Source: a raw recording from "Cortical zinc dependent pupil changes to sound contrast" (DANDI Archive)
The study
The authors play background sounds (dynamic random chords) of equal mean level but low or high contrast (narrow or wide spread of sound levels) to awake head-fixed mice, while imaging auditory cortex and filming the pupil. They ask whether contrast changes pupil diameter and whether this depends on zinc released at cortical synapses, using the extracellular zinc chelator ZX1, ACSF vehicle, and mice lacking the vesicular zinc transporter ZnT3.

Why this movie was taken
It is one whole trial of many, not chosen for what it shows; ZnT3 knockout male AA0327, 50 days old, baseline before any chelator. Two-photon imaging of right auditory cortex, 5 frames/s, 170 frames, 0 to 33.8 s. Virally delivered GCaMP6f (CaMKII promoter, mainly excitatory neurons) brightens as calcium rises with firing. Left: fluorescence, fixed contrast. Right: dF/F against each pixel's 25th percentile in the clip, -9.2% (black) to +139% (white); field-wide mottling there can be the brain shifting in depth, not firing. No sound 0-4 s; low contrast (50-60 dB) 4-14 s; high contrast (40-70 dB) 14-24 s; no sound after 24 s. Authors' motion-corrected copy, smoothed over three frames; no bleaching correction was added. Scale not recorded; orientation uncertain; no pupil trace is given.

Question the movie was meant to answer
Does fluorescence in auditory cortex change with sound onset, contrast switch or sound offset in a mouse without synaptic vesicle zinc, and where, or does the image mainly shift?

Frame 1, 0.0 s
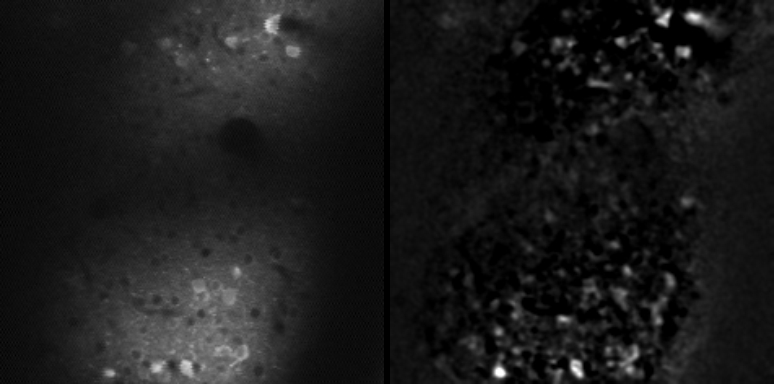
In this awake mouse's auditory cortex, excitatory neurons that took up the virus report their firing through GCaMP6f: spikes open voltage-gated calcium channels, and the sensor brightens within a fraction of a second and fades over roughly a second. Two patches of labelled tissue show bright somata set in a glowing felt of dendrites and axons. The small dark discs are probably unlabelled cell bodies or vessels cut across, and the large round void between the patches is perhaps a bigger vessel.

Normally, thalamic input drives these cells at sound onset, and cortical circuits adjust their gain to contrast. In other work, many cortical glutamatergic terminals co-release zinc, loaded into vesicles by ZnT3; it modulates NMDA and AMPA receptors and raises the gain of principal neurons' sound responses (PMC5876454). This knockout lacks vesicular zinc, so the trial asks what sound and contrast responses remain without it.

No sound is playing yet, so any firing now would be spontaneous or tied to arousal. A few somata in both patches sit above their baseline, but bright spots lie beside black ones throughout the labelled tissue. That pattern fits tissue displaced from its usual position, probably by movement of the animal, so I would not yet read these spots as activity. The comb-like edge on some cells is a scan-line offset and says nothing about movement.

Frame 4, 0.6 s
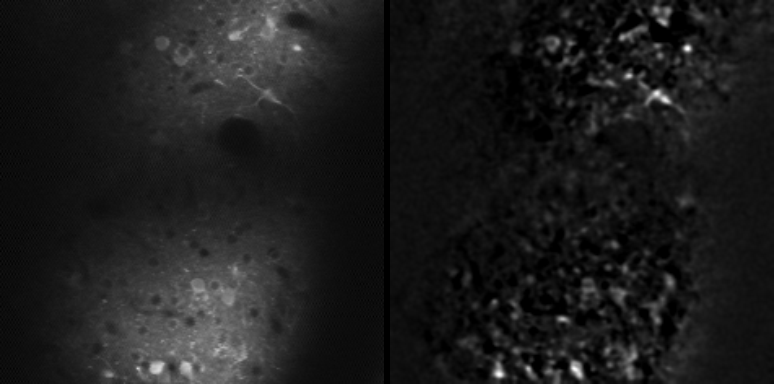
The cortex is moving through the imaging plane, so different parts of its cells come into view; this is not a wave of firing. Within 0.4 s, a branched process, probably a neuron's dendrites near their branch point, emerges above the large void, while two ring-shaped somata sharpen in the same patch and a blocky bright cell there shrinks to a spot. In the other patch, a looped process breaks up and comb-edged somata become round. Firing can brighten a cell, but it cannot replace one set of outlines and unlabelled dark discs with another.

Most of the change is over by 0.4 s, and the deep deficit across the upper patch has partly lifted, as if the tissue were settling back from a brief displacement, perhaps a body movement. The branched process stands well above its baseline, so it could also carry calcium, but its arrival with the shift hides that. With no sound playing, none of this is a sound response.

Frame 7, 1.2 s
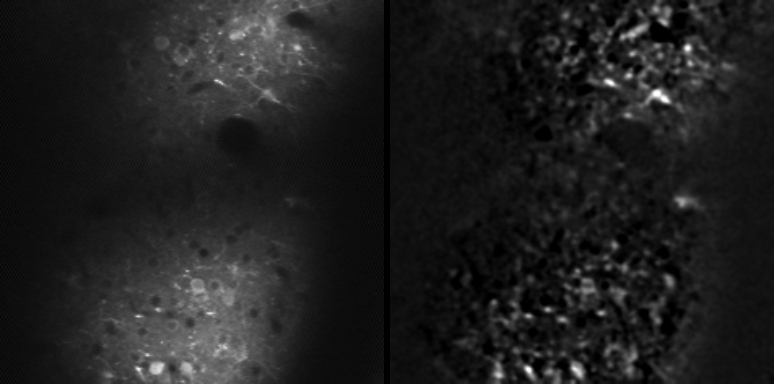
The cortex is still settling, more slowly now, and its plane cuts through more of the neurons' fine processes. Thin fibres sharpen beside the branched process in the upper patch and short bright segments appear among the somata of the lower one, while the two ring-shaped somata of the upper patch fade. Gains and losses in neighbouring structures point to a small further shift in depth, perhaps from posture or breathing, so most of the first displacement was not simply undone by 0.4 s.

The diffuse felt of both patches also brightens through 1.2 s, by several percent in the upper patch and about 2% in the lower. That could be the same settling, or the beginning of spontaneous network activity.

Two places could hold spontaneous calcium too. A short segment next to the branched process brightens, and a small process in the dim tissue between the patches climbs steadily from 0.6 s. The latter also lengthens and changes shape, which favours its moving into view. The animal is still in silence, so nothing here is sound-evoked.

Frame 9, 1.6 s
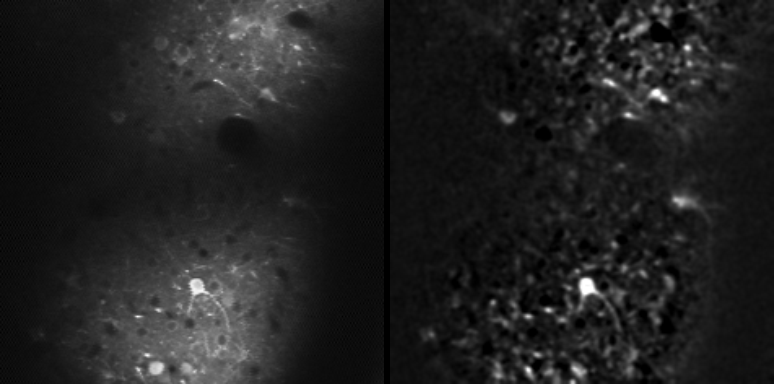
A single excitatory neuron in the lower patch fires, the first convincing activity in this trial. Its soma was already in view at 1.2 s; it brightens by 1.4 s and far more by 1.6 s, reaching the top of the dF/F scale, and two processes light up from it, one a long curved dendrite. The unlabelled dark discs around it keep their places and neighbouring cells barely change, which a shift in depth would not spare. Probably a burst of spikes opened calcium channels in the soma and, by back-propagating, in the dendrites; the smoothing blurs its onset by about a frame.

A second, crescent-shaped soma emerges at 1.6 s in the dim tissue beside the large void, probably firing too, with GCaMP excluded from its nucleus. Some depth shift continues in the upper patch, where the branched process loses part of its outline. Both cells act in silence, so this is spontaneous or arousal-linked firing, and it needs no vesicular zinc.

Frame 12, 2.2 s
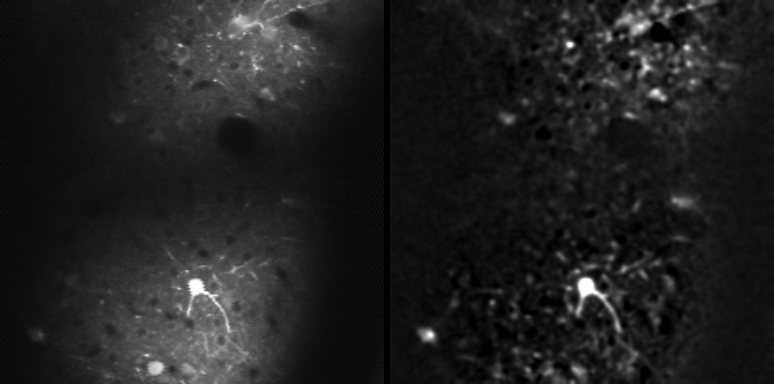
The firing neuron in the lower patch is still being driven: its soma stays at the top of the dF/F scale, and both dendrites brighten further, with a fine branch now visible beyond the curved one. GCaMP6f would begin to fade within this time after a single brief burst, so it has probably kept spiking since 1.4 s. A second soma at that patch's far edge rises mainly between 1.6 and 2.0 s, then levels off. A faint process leads from it, so it is probably another spontaneously active cell. The crescent-shaped soma peaks at 1.8 s and dims.

These cells fire on top of a diffuse rise: the felt of both patches and the dim tissue between them brighten together, peaking around 1.8-2.2 s. That may be a spontaneous or arousal-linked wave of activity in many fine processes, although the plane is still shifting in depth and could contribute.

The branched process above the void loses its dendrites, leaving a compact triangular soma, so it was probably one neuron whose branches have left the plane. A soma with long dendrites emerges beside the upper vessel; it may be firing, but the shift hides that. All of this precedes sound.

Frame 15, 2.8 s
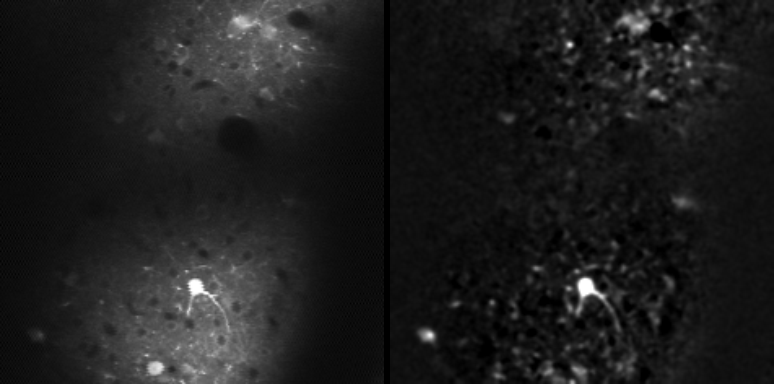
The calcium signal in the strongly firing lower-patch neuron is now receding from its dendrites. The curved dendrite dims gradually from 2.2 to 2.8 s and the fine branch beyond it nearly vanishes, so spiking has probably slowed or stopped. Thin dendrites, with much membrane for their volume, usually clear calcium faster than a soma. This soma stays at the top of both display scales, which would hide an early fall. The active soma at the patch's far edge dims only slightly.

Elsewhere, the crescent-shaped soma and the process between the patches keep fading. The cell beside the upper vessel largely loses its long dendrites while its soma remains, and the lower patch's thin fibres weaken. The unlabelled dark discs mostly hold their places, so no large displacement occurs, but a slow settling in depth could dim fine processes in both patches alongside any calcium decay. No new cell clearly fires, and the animal is still in silence.

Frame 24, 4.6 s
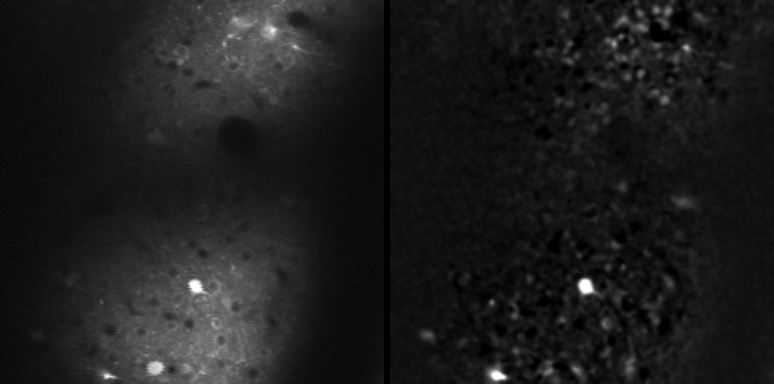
Another excitatory neuron begins firing before the sound starts. From 2.8 s a soma at the lower patch's outer edge climbs, nearing the top of the dF/F scale by 3.2-3.4 s, with a short process, while the bright soma beside it holds steady, so this is probably spontaneous spiking rather than a shift in depth. It is still bright at 4.6 s. The first strongly firing neuron loses its dendritic signal almost completely by 4.0 s, yet its soma stays at the display ceiling. Calcium may clear more slowly there, or some spiking may continue. Its shorter dendrite also changes outline, so drift out of the plane probably contributes. The other active soma at that patch's far edge fades.

Low-contrast sound begins at 4.0 s without a clear shared rise. The lower patch's felt, creeping up since about 3 s, crests at 4.0-4.2 s and drops about 2% by 4.6 s; since the climb starts before the sound, I would not call it evoked. A faint ring-shaped soma in the lower patch is the best onset candidate: it rises from 4.0 s and peaks at 4.4 s, as a brief burst at sound onset would make it do. However, fine structure changes in both patches at this moment, so a small depth shift could also reveal it.

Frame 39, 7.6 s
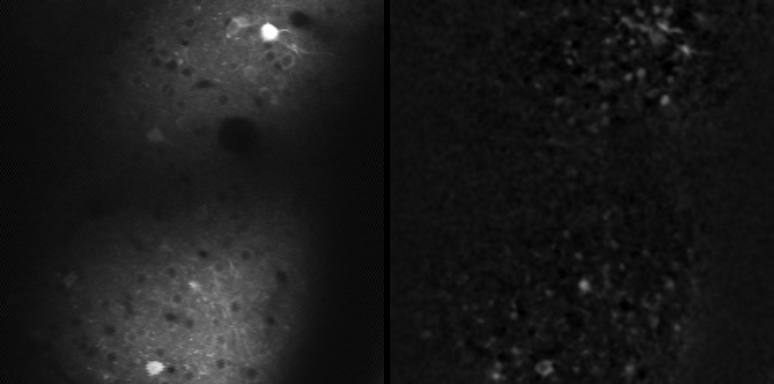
The cortex is drifting slowly back toward the depth it occupies for most of the trial, and no sustained sound-evoked firing stands out 3.6 s into the low-contrast sound. The faint ring-shaped cell that rose at onset decays smoothly and is gone by 5.6 s, about the time GCaMP6f takes to clear after a brief burst, which strengthens its case as an onset response without removing the drift.

The largest apparent response is a soma beside the upper vessel, a neighbour of the one that showed long dendrites at 2.2 s. Its fluorescence climbs from just after sound onset to well over one and a half times its starting value by 7.6 s. It turns from blurred to sharp as it brightens, its dendrites sharpen and the mottling fades across both patches, so much of this is probably the soma coming into the plane. Sound-driven calcium could add to it.

Meanwhile the first strongly firing neuron dims smoothly to a weak spot, and the outer-edge soma fades alongside it. GCaMP6f usually decays faster than this once spiking stops, so spiking may be tapering off, but these cells are probably also sliding out of the plane. Displacement may therefore explain some of the persistence I attributed to slow calcium clearance or continued spiking.

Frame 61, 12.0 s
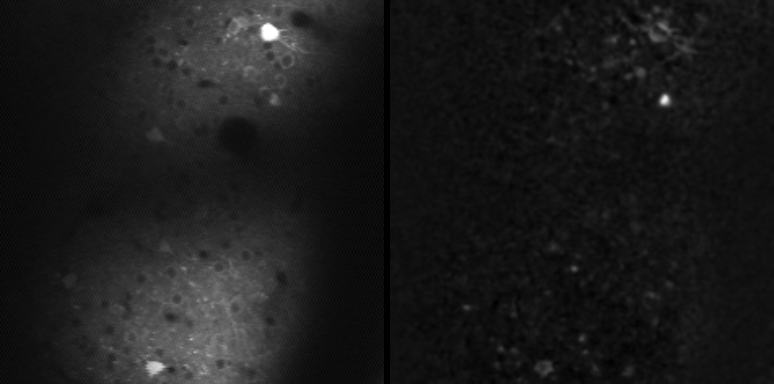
A small excitatory neuron in the upper patch, between the ring-shaped somata and the large void, is probably firing repeatedly during the low-contrast sound. Its soma climbs gradually from 7.6 to 9.8 s, sinks until 11.2 s, then rises again to its brightest by 12.0 s, as if spiking waxed, eased and resumed. Depth shift explains this poorly: the cell brightens while the mottling around it dies away, and its neighbours change far less. Some mottling returns to the upper patch at 12.0 s, so a small shift may add to the last rise. The cell starts well after sound onset, so it could be following particular chords or firing spontaneously; one trial cannot separate these.

Around it, the ring-shaped somata sharpen and both patches settle near baseline, supporting the slow return to the usual depth. The first strongly firing neuron finishes fading. A long thin process in the lower patch stands out at 9.0 s and is gone by 9.8 s, from either dendritic calcium or drift. No population-wide response to the sound appears.

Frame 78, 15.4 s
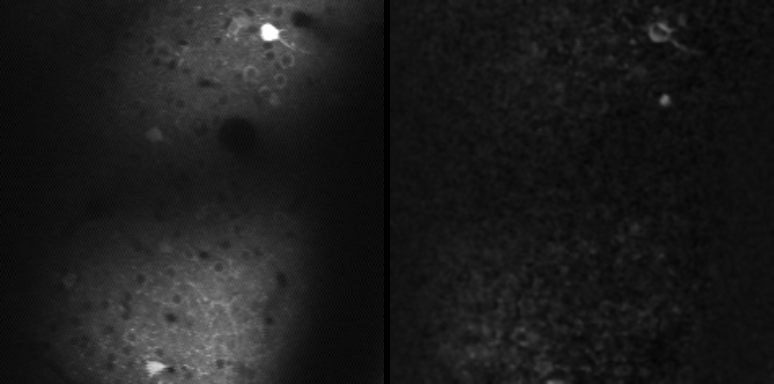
The contrast switch at 14.0 s brings no burst among the resolved somata, but the felt of dendrites and axons in the lower patch brightens in a step within about 0.4 s of it. The lift is smooth, strongest on one flank, where fluorescence rises roughly 6%, absent on the opposite flank and slight in the upper patch. It holds through 15.4 s, with a faint ring-shaped soma emerging inside it. The wider sound-level swings are probably driving many inputs there, too finely spread to resolve as cells, and this needs no vesicular zinc. The unlabelled dark discs and fine fibres barely change across the step, whereas the far larger drift of 5-9 s left this felt almost flat, so a depth shift is a weaker explanation, though a slight tilt is not excluded. A structure cut by the patch's outermost edge also flashes, peaking at 14.2 s and half faded by 15.0 s.

The small upper-patch neuron stays bright until 13.6 s and falls to its weakest of the interval at 14.8 s. Its spiking probably eases around the switch, but the decline had begun slightly earlier and it had waxed and waned before. A short lower-patch process peaks near 13.2 s and is fading by 13.6 s, perhaps a brief dendritic calcium event.

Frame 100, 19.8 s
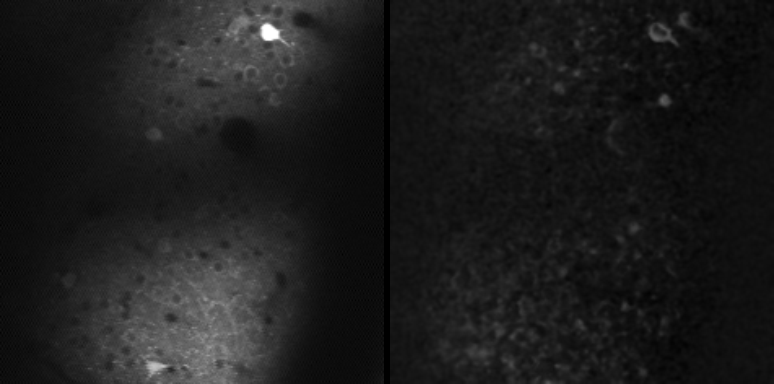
The lower patch's felt stays bright under the high-contrast sound. The lift that began at the switch is still close to its 15.4 s level at 19.8 s, so it is a sustained change, as continued synaptic drive from the louder and softer chords would produce. Fine mottling joins it from about 16 s, when fine structure changes slightly, so a small depth shift is superimposed rather than the whole cause. No set of resolved neurons fires with it. The upper patch gains speckle by 19.8 s as one ring-shaped soma loses its outline and a dark slit, perhaps a capillary, lengthens. Faint crescents along one side of both the large void and the upper vessel also suggest slow movement, although slight vessel narrowing could contribute.

The small upper-patch neuron is dim at 16.2 s, rises to a modest peak near 17.8 s and is weak again from 19.0 to 19.8 s. It still waxes and wanes, but its average is about half that of the late low-contrast period. That fits a lower drive or gain at high contrast, as described for mouse auditory cortex (PMC6230796), yet one fluctuating cell cannot show it. A tiny spot in the lower patch appears at 18.4 s, stays through 19.0 s and is gone by 19.8 s, perhaps brief calcium in one process.

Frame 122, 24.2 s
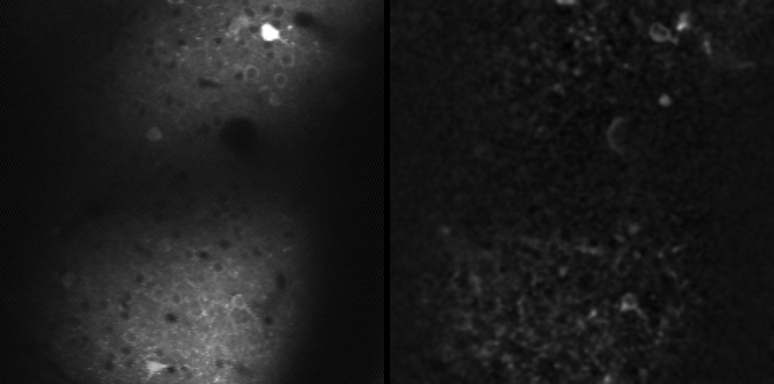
The small upper-patch neuron goes through another cycle of probable spiking late in the high-contrast sound: its soma climbs from 20.6 s to a peak near 23.0 s, as high as some of its low-contrast peaks, then falls to a weak glow by 24.2 s. Since the decline has begun by 23.4 s, sound offset at 24.0 s did not start it. A blurred spot in the dim tissue below the void appears at 21.2 s and fades by 22.8 s, fitting a brief calcium transient in a cell or process slightly out of focus. A beaded fibre beside the brightest upper-patch soma is prominent only around 22.0 s, perhaps a brief calcium event.

The lower patch's felt has sagged slowly from its earlier lift, then turns up again at offset. In the same few tenths of a second several separate structures light: a compact process beside the upper vessel, a soma cut by the upper patch's outer edge, a process at the lower patch's inner margin, and a ring-shaped soma with dendrites in the lower patch. Neighbouring ring-shaped somata and unlabelled discs keep their places, so calcium entry is more likely than movement. The near-simultaneous start suggests an offset response, or a brief change of arousal at the moment the sound stops.

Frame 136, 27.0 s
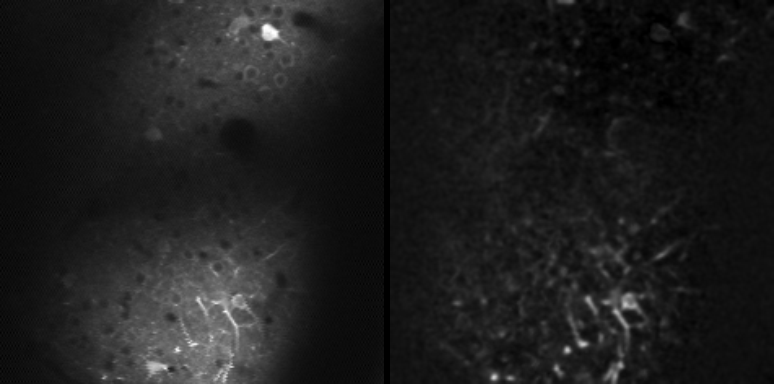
A handful of excitatory neurons fire just after sound offset. The compact process beside the upper vessel peaks by 24.2-24.4 s, the ring-shaped soma by 24.6 s, the edge soma with its branching dendrite between 24.6 and 24.8 s, and the wedge-shaped cell or process at the lower patch's inner margin by 25.0 s; each then decays, the dendrite faster than its soma. The lower patch's felt lifts with them, now on both flanks, and sinks back by 26 s. Rings, discs and vessel outlines stay in place, so these are calcium transients. Offset responses are common in mouse auditory cortex (PMC8057817), but a startle or arousal change at the silence would look similar in one trial. The small upper-patch neuron does not join in and finishes fading.

From 26.0 s a second bout builds in silence. The outer-edge soma that fired before the sound brightens again, a beaded dendrite fills beside it, and between 26.6 and 27.0 s a rod-like process, a forked dendrite and the tissue joining them light together next to the ring-shaped soma, which also rises. They appear in place while the dark discs around them hold still, so this is probably dendritic calcium from several neurons, starting too late to be a clear offset response.

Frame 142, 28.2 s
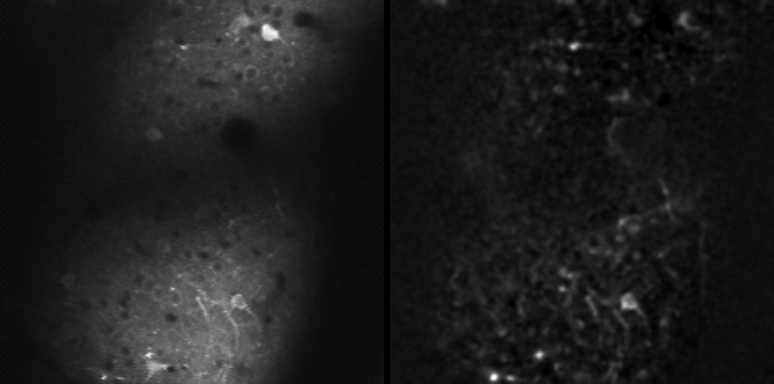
The second bout passes from one set of processes to another in the lower patch. The forked dendrite, rod-like process and the hub between them fade after 27.0 s, a slanting beaded dendrite beside them peaks near 27.6 s, the outer-edge soma reaches its own peak at 27.4-27.6 s, and a compact spot beside the steadily bright soma follows at 27.8 s. In the upper patch, a short fibre with a bright spot comes up at 28.0-28.2 s. Each rises in a few tenths of a second and falls more slowly, at its own time, while unlabelled discs and ring-shaped somata in both patches keep their places. That favours neurons and dendrites taking turns to fire over the tissue sliding in depth, though a shift of a micrometre or two could still alter the thinnest processes.

The ring-shaped soma peaks at 27.2-27.4 s and decays slowly, perhaps with a few further spikes. A diffuse process in the dim tissue beside the void comes and goes between 27.2 and 28.0 s, probably the same kind of event out of focus.

The very bright soma beside the upper vessel dims steadily from 26.2 s and falls below its baseline by 28.2 s with its neighbours unmoved, so its calcium has probably dropped. The bout began over two seconds after offset and is more likely spontaneous or arousal-linked than a sound response.

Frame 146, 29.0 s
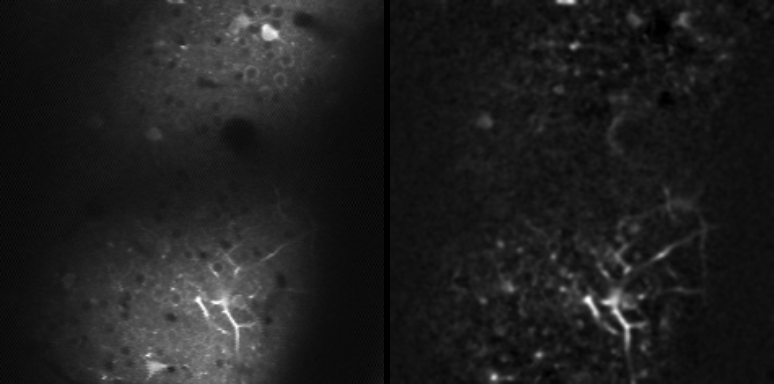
The second excitatory neuron beside the ring-shaped one probably fires a stronger burst. Its hub and forked dendrite, lit briefly at 27.0 s and faint since about 27.8 s, brighten together from 28.4 s, sharply by 28.6 s, and peak by 29.0 s; the rod-like process leads them by about a frame. Back-propagating spikes would fill connected dendrites like this. The hub is probably the edge of a soma just out of focus, and a long branch reaching the patch margin lights with it. The same branches return with the same outlines, and the unlabelled discs around them have not moved, so displacement is an unlikely cause. Some dendrites I assigned to the ring-shaped cell therefore belong to this neighbour.

Other cells act independently. The ring-shaped soma keeps fading from its earlier peak, while the soma at the upper patch's outer edge, active just after offset, brightens again between 28.4 and 28.8 s. Its rise with the hub could reflect shared input or chance. A faint soma appears at 29.0 s in the dim tissue beyond the void.

Five seconds after sound offset, this is more likely spontaneous or arousal-linked firing than a sound response.

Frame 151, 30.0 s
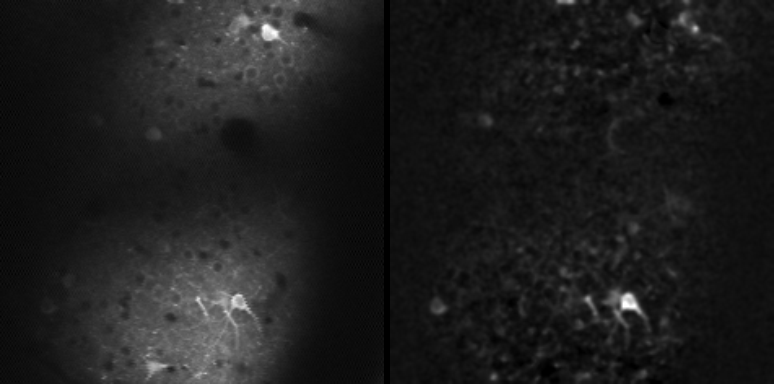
The ring-shaped excitatory neuron beside the hub fires its strongest burst of the trial so far. Its soma is faint at 29.4 s, clearer by 29.8 s, then nears the top of the dF/F scale at 30.0 s with one curved dendrite, while most tissue around it stays near baseline. So selective a rise, in a cell that keeps its outline while the unlabelled discs around it hold still, is what calcium entry during spiking would produce.

The hub's branches and long margin dendrite dim smoothly from 29.2 s, and the rod-like process shortens as its far end fades. This is the slow fall expected as calcium is cleared after their burst, so the two neighbours fire about a second apart rather than together.

Two small somata in dim tissue brighten at different times: the one beyond the void peaks near 29.2-29.4 s, another outside the lower patch near 29.8 s. These are perhaps separate spontaneous transients, since no sound has played for over five seconds. The bright soma beside the upper vessel recovers toward its baseline.

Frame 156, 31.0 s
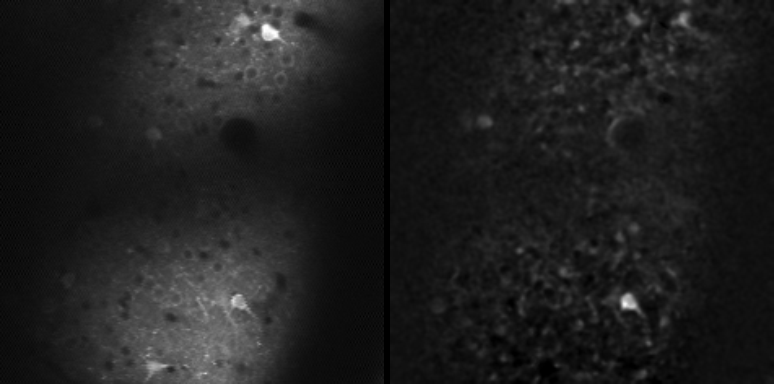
The ring-shaped neuron's firing passes its peak and its calcium begins to clear. The soma and its curved dendrite are strongest near 30.2-30.4 s, then both dim gradually through 31.0 s while the soma keeps its place and outline. That rise and slower fall over about a second fit a short burst of spikes followed by GCaMP6f decay. The neighbouring hub, its branches and the rod-like process continue to fade over the same interval, still clearing from their earlier burst.

The small soma outside the lower patch fades mostly by 30.4 s, consistent with a brief spontaneous transient, whereas the one beyond the void brightens slightly again and holds, so its earlier peak was not a single event.

From 30.4 s the felt of the upper patch brightens as a whole, about 4-5% by 31.0 s, while the lower patch's does not. Ring-shaped somata and dark discs there stay sharply in place, so this looks like diffuse activity in many fine processes rather than a shift in depth. It is the first patch-wide rise of the trial led by the upper patch in settled tissue, and it comes seven seconds into silence.

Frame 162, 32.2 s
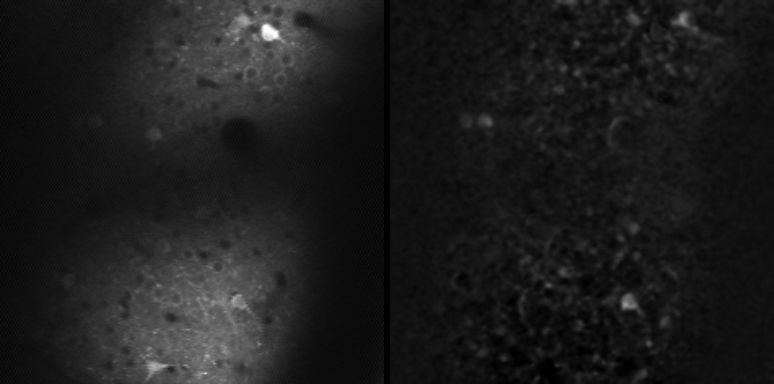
The upper patch's diffuse brightening crests and ends, while the lower patch's stays flat or falls. Its felt is highest at 31.2-31.4 s, holds to about 31.8 s and returns to its earlier level by 32.4 s, and the soma beside the upper vessel rises and falls with it. The discs, ring-shaped somata and void keep their outlines throughout, so many fine processes there probably carried calcium together, perhaps in a spontaneous or arousal-linked wave limited to that patch; a slight uneven depth change remains possible. The void's rim brightens in step, as tissue bordering the active patch would. Two short segments in the dim tissue below the void appear and fade over the same time, perhaps one process carrying calcium.

The ring-shaped neuron keeps losing signal from its soma, while its curved dendrite stays visible until about 31.8 s and then fades. That slow tail outlasts a simple GCaMP6f decay after one burst, so a few later spikes probably contribute.

Beyond the void, a second faint soma brightens gradually beside the one already raised, reaching only a modest level by 32.0 s; it may be weakly active. Eight seconds after offset, none of this is tied to the sound.

